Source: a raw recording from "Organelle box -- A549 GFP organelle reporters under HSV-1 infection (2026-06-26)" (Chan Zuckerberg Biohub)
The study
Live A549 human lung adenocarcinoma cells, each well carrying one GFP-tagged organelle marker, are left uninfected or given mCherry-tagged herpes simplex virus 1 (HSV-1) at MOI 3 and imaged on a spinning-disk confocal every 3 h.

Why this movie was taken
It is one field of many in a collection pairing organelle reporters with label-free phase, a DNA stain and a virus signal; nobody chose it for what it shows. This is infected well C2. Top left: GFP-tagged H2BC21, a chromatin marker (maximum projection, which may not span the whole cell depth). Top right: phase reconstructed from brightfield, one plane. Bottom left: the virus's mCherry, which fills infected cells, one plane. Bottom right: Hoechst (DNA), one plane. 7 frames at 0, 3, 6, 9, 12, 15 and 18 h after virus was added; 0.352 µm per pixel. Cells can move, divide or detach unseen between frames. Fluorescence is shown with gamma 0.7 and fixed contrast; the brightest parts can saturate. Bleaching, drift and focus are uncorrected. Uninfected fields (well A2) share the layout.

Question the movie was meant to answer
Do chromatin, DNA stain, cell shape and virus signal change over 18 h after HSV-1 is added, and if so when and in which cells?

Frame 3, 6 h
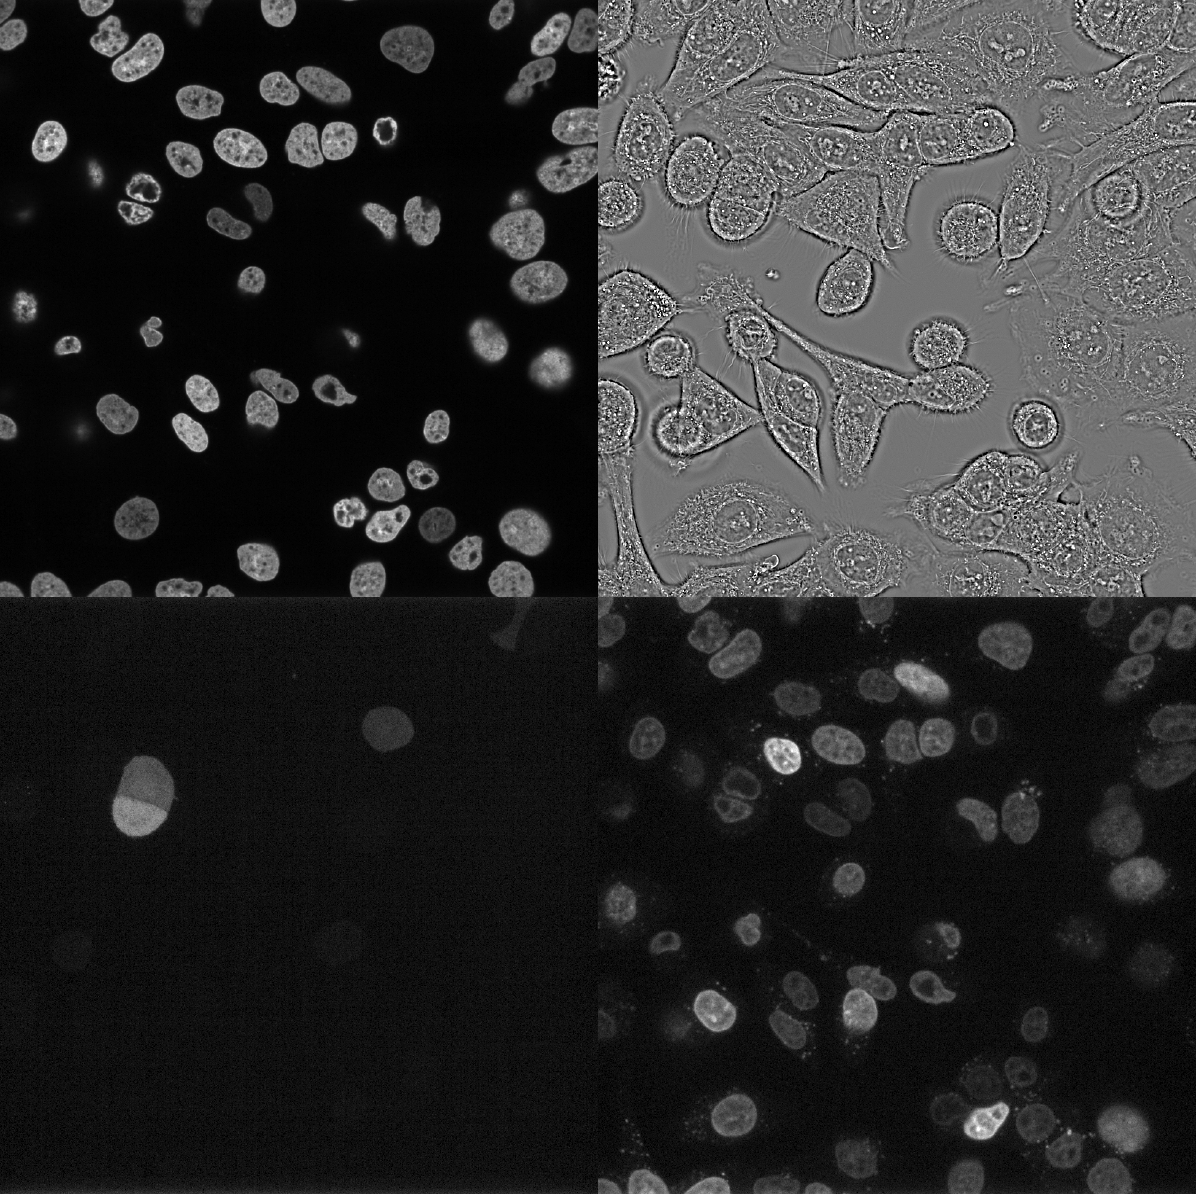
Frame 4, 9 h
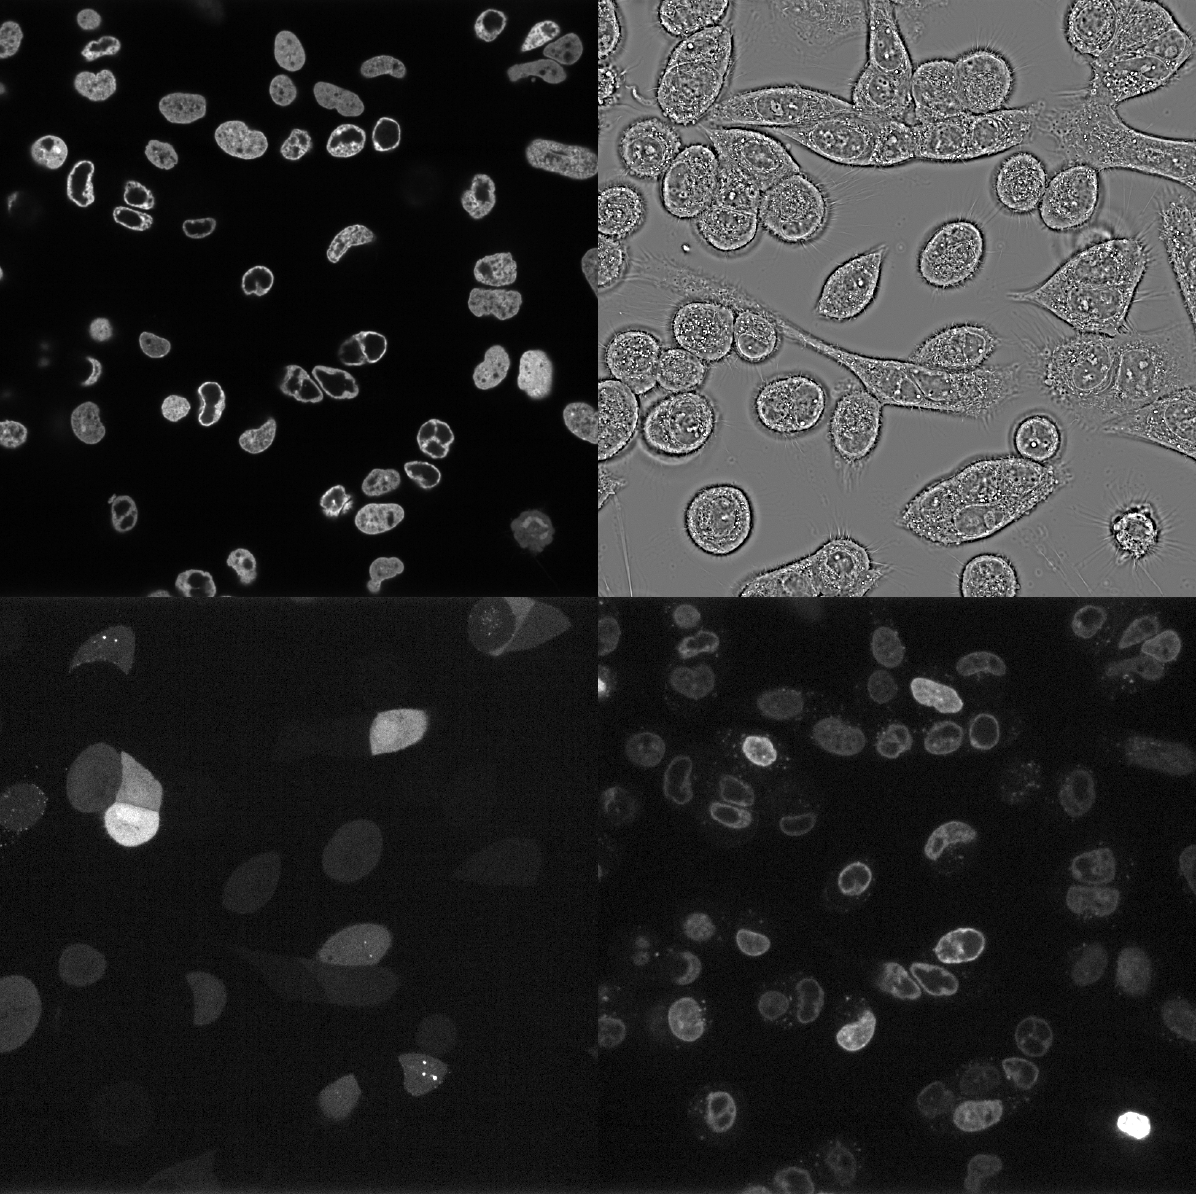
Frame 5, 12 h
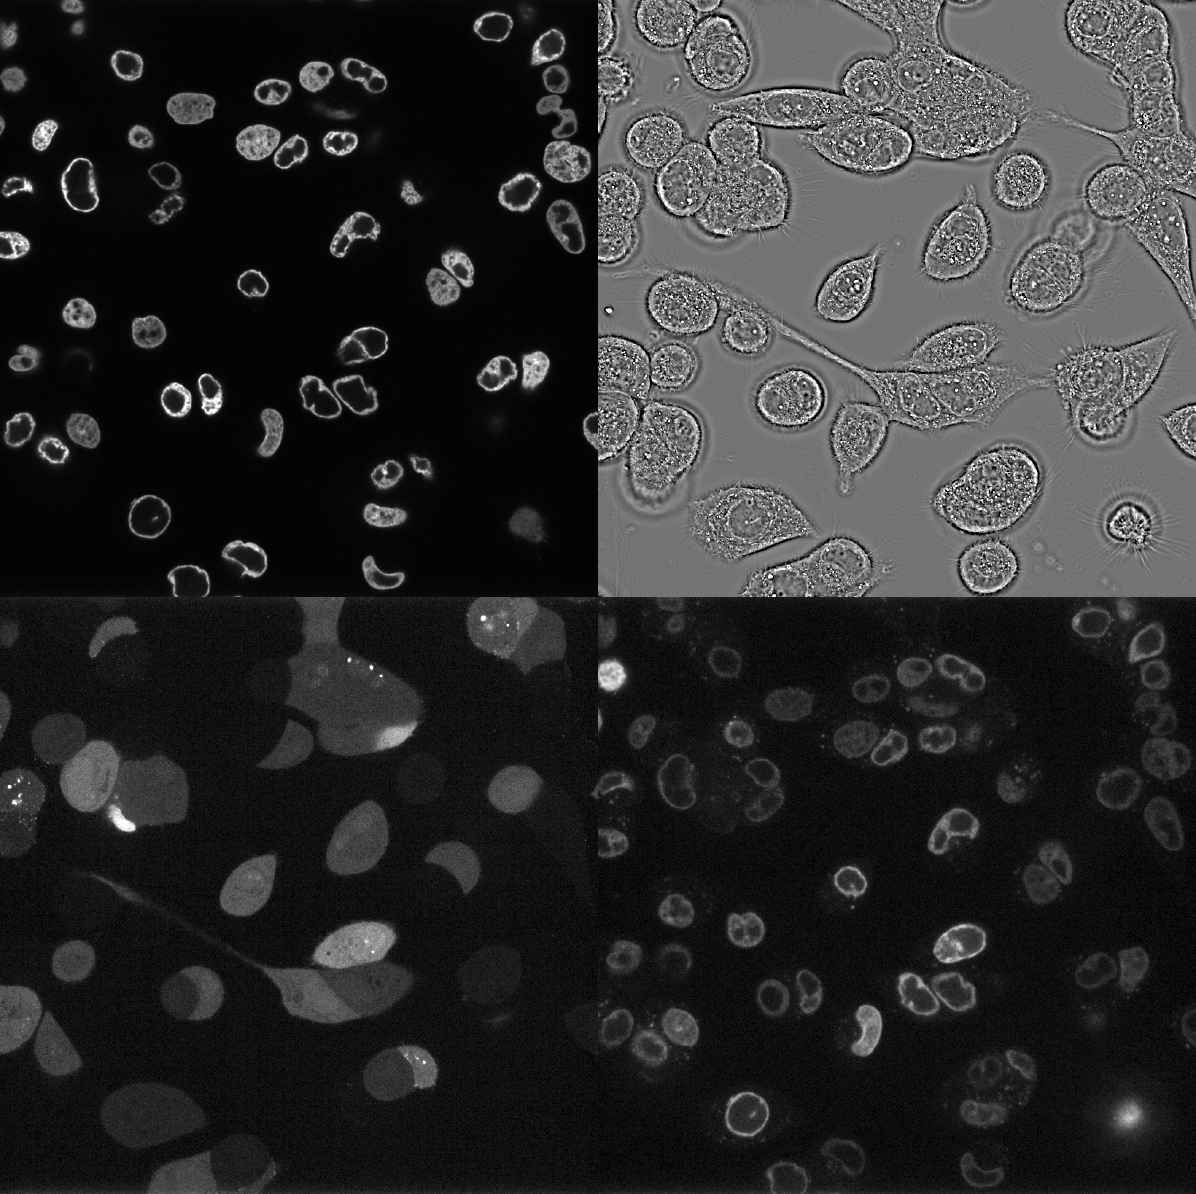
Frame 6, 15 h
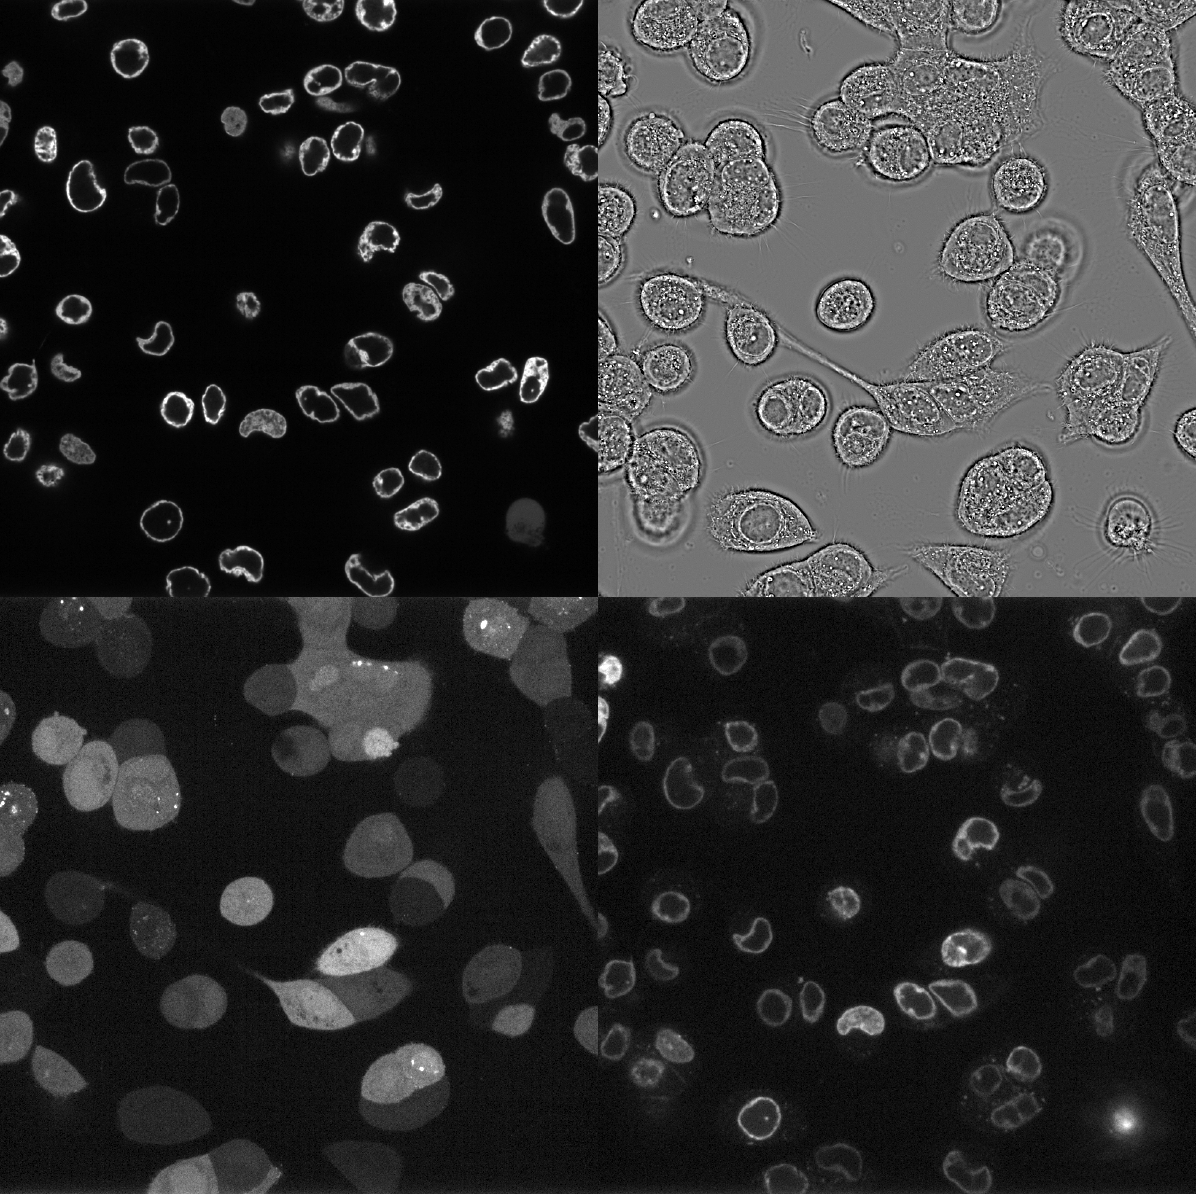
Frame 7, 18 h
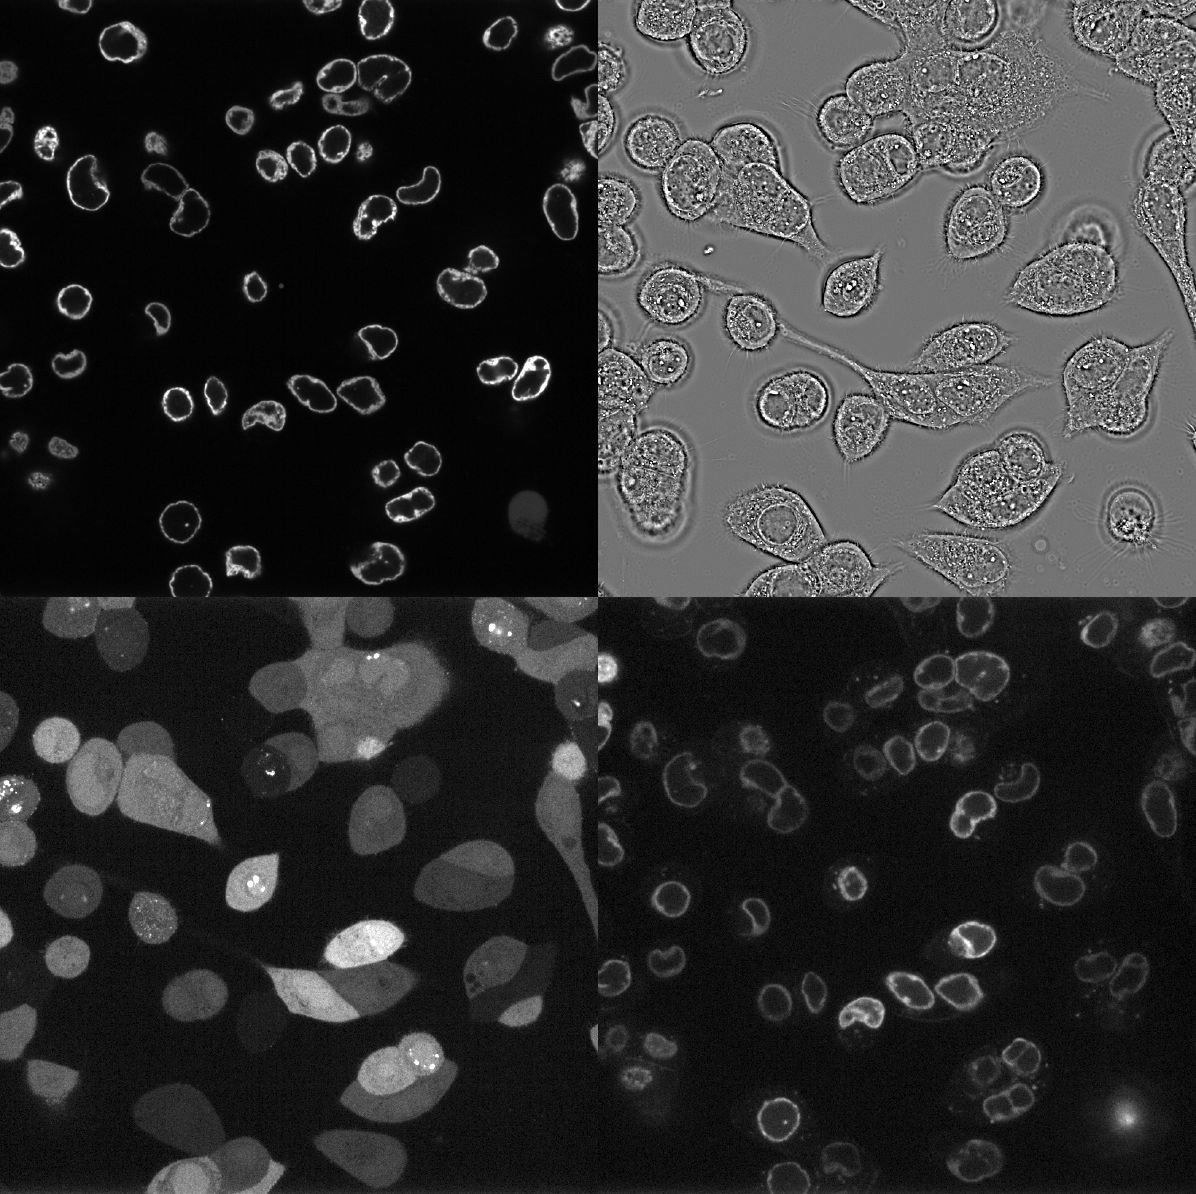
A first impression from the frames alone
In both groups that appear to fuse, the earliest and brightest cell is left out and shrinks to a small intense remnant at the edge. At 9 h each group holds one strongly mCherry-positive cell of normal size. By 12 h its neighbours form a broad, even, dimmer body, while the brightest cell is only an intense crescent (first group) or a small edge patch (upper mass). The patch stays bright and becomes a knobbly small cell by 15 h. The crescent is gone at 15 h, when the body beside it is brighter. In both groups the cell furthest into infection does not share its reporter when fusion appears to happen. Known work shows that cells expressing gD can resist HSV entry by occupying receptors. Here that could keep an early cell out of a syncytium, or the cell could be dying, extruded or engulfed. Two cases only, and the mCherry is a single plane.

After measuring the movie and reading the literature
Earliest infected cells shrink to bright slivers
In a few places one of the first brightly infected cells dwindles in the picture to a small bright sliver beside its neighbours, but in one of the two reported cases the neighbouring body is probably another cell that moved in, and early bright cells are not lost more often than other cells overall.

First, what could not be tested: these movies hold one mCherry plane, no membrane marker and no death dye, so where the lost cells went, and why, is inferred. The test that could be run, whether the brightest nuclei are lost more often, came out against a special fate overall: 4 of 30, against 20 of 244 other mCherry-positive and 24 of 194 uninfected nuclei. From 9 to 12 h alone it is 3 of 6 against 4 of 58, a post hoc interval that includes the reported events.

Seen. In 2 of 2 reported sites a bright early cell becomes a sliver. In 1 of 2 it remains distinct beside a body that may be fused.

Upper left. The pair's nuclei carry H2B-GFP 169 and 184 at 9 h; the body's two nuclei at 12 h carry 58 and 93, like low-H2B nuclei approaching from the right since 3 h. A drop to 0.34 or less is seen in 1 of 44 matched mCherry-positive nuclei, and to 0.5 or less in 4 of 44. So the body is probably another cell that moved in; one pair nucleus within it is not excluded, and one low-H2B nucleus was not seen at 9 h. The crescent (197 to 42 µm²) keeps its brightness, has no nuclear GFP, and is absent at 15 h.

Upper centre. Several nuclei share even mCherry at 15 h, so fusion is plausible. The brightest cell falls from 249 to 95, 91 and 47 µm² without dilution (mean 0.40 to 0.54); its nuclear GFP goes from 168 to 4, then 32 and 76. Return suggests movement in depth; the compact signal and knobbly phase fit dying too.

Other fields. One sliver each in C2_3 (121 to 9 µm²) and B2_12 (nucleus visible, then gone), neither with clear fusion; none noticed in B2_4. By eye 2 of about 19 early sites collapse. In one B2_12 pair an earlier cell stays whole while mCherry evens out with its neighbour, a possible counterexample.

Could imaging produce it? Yes, in part. A single mCherry plane turns an overlapped or raised cell into a sliver, the GFP projection may not span the depth, and 3 h gaps let a different cell replace the tracked one. That does not explain why the upper left pair never reappears.

Explanation. Rounding and displacement or loss of infected cells, seen in one plane, about 60%; death or detachment overlaps with it and explains 3 of 4 sites at least as well. gD-based exclusion is untested and unlikely: the nearest paper opened, PMC5962101, reports that infected cells driven to fuse prefer infected partners. What is left as new is one untested hint, in one group. The archive's GFP and phase stacks could test it.

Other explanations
1. Death, lysis or full detachment of the early cell (about 45%; overlaps with displacement). For: no return at 3 of 4 sites; knobbly body in group 2. Against: no death dye; most early expressors stay in place (by eye).
2. Engulfment or cell-in-cell (about 15%). For: the C2_3 crescent lies around a dark round cell on two sides. Against: overlapping rounded cells look the same in one plane.
3. Exclusion from fusion because gD occupies or removes nectin-1 (about 3%; untested, no staining). For: group 2's remnant is undiluted with a sharp edge beside a probably fused body. Against: group 1 is probably not such a fusion; 2 slivers lack clear fusion; in PMC5962101 HSV-1-infected cells driven to fuse prefer infected partners.
4. One or both pair cells fused into the group 1 body (about 15%). For: one nucleus ratio (0.51) is within the observed tail (4 of 44 at or below 0.5); the second low-H2B nucleus was not seen at 9 h. Against: the other ratio (0.34) is reached by 1 of 44; mCherry falls.
5. Saturation, drift or frame artefact (under 2%).
Possible counterexample: one B2_12 pair, in which the earlier cell stays full size while mCherry evens out with a binucleate neighbour (0.030 to 0.099, against 0.097); fusion or independent expression.

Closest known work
Nearest opened: PMC5962101 (passages), HSV-1 cell fusion. Same: which infected cells fuse; says fusion rarely occurs in HSV-1 infections, and that wild-type-infected cells driven to fuse with salubrinal, and gKsyn-infected cells, prefer infected partners. Different: Vero cells, drug or mutation; early expressors not followed in the passages read.
PMC10950026 (passages): gD-dependent nectin-1 loss blocks superinfection; entry, not cell fusion.
PMC4810564 (passages): gD-independent superinfection exclusion; not syncytia.
PMC10066035 (passages): extrusion of enterovirus A71-infected cells; other virus and tissue.
PMC11998495, PMC11852777, PMC9257086 (abstracts only): shedding or extrusion of infected cells.
Left as new: only an untested hint (group 2) that a bright early cell can remain separate beside a merging HSV-1 body.

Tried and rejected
Not run, needed: z-stack depth of the lost cells, membrane marker, death dye, gD and nectin-1 staining (not in these movies).
Run and against a special fate of early cells: nuclear loss by mCherry class; followed intact bright cells; montages.
Weakened by my own test: 'the group 1 body contains no pair nucleus' is now probable, not certain (ratios).
Rejected: duplicate frames, drift, saturation.
Unused: a check values for the neighbour nucleus at 6, 15 and 18 h (merged outlines); a check seed miss in B2_12 at 9 h, remeasured in a check. Whole-field mCherry cell segmentation was not attempted.

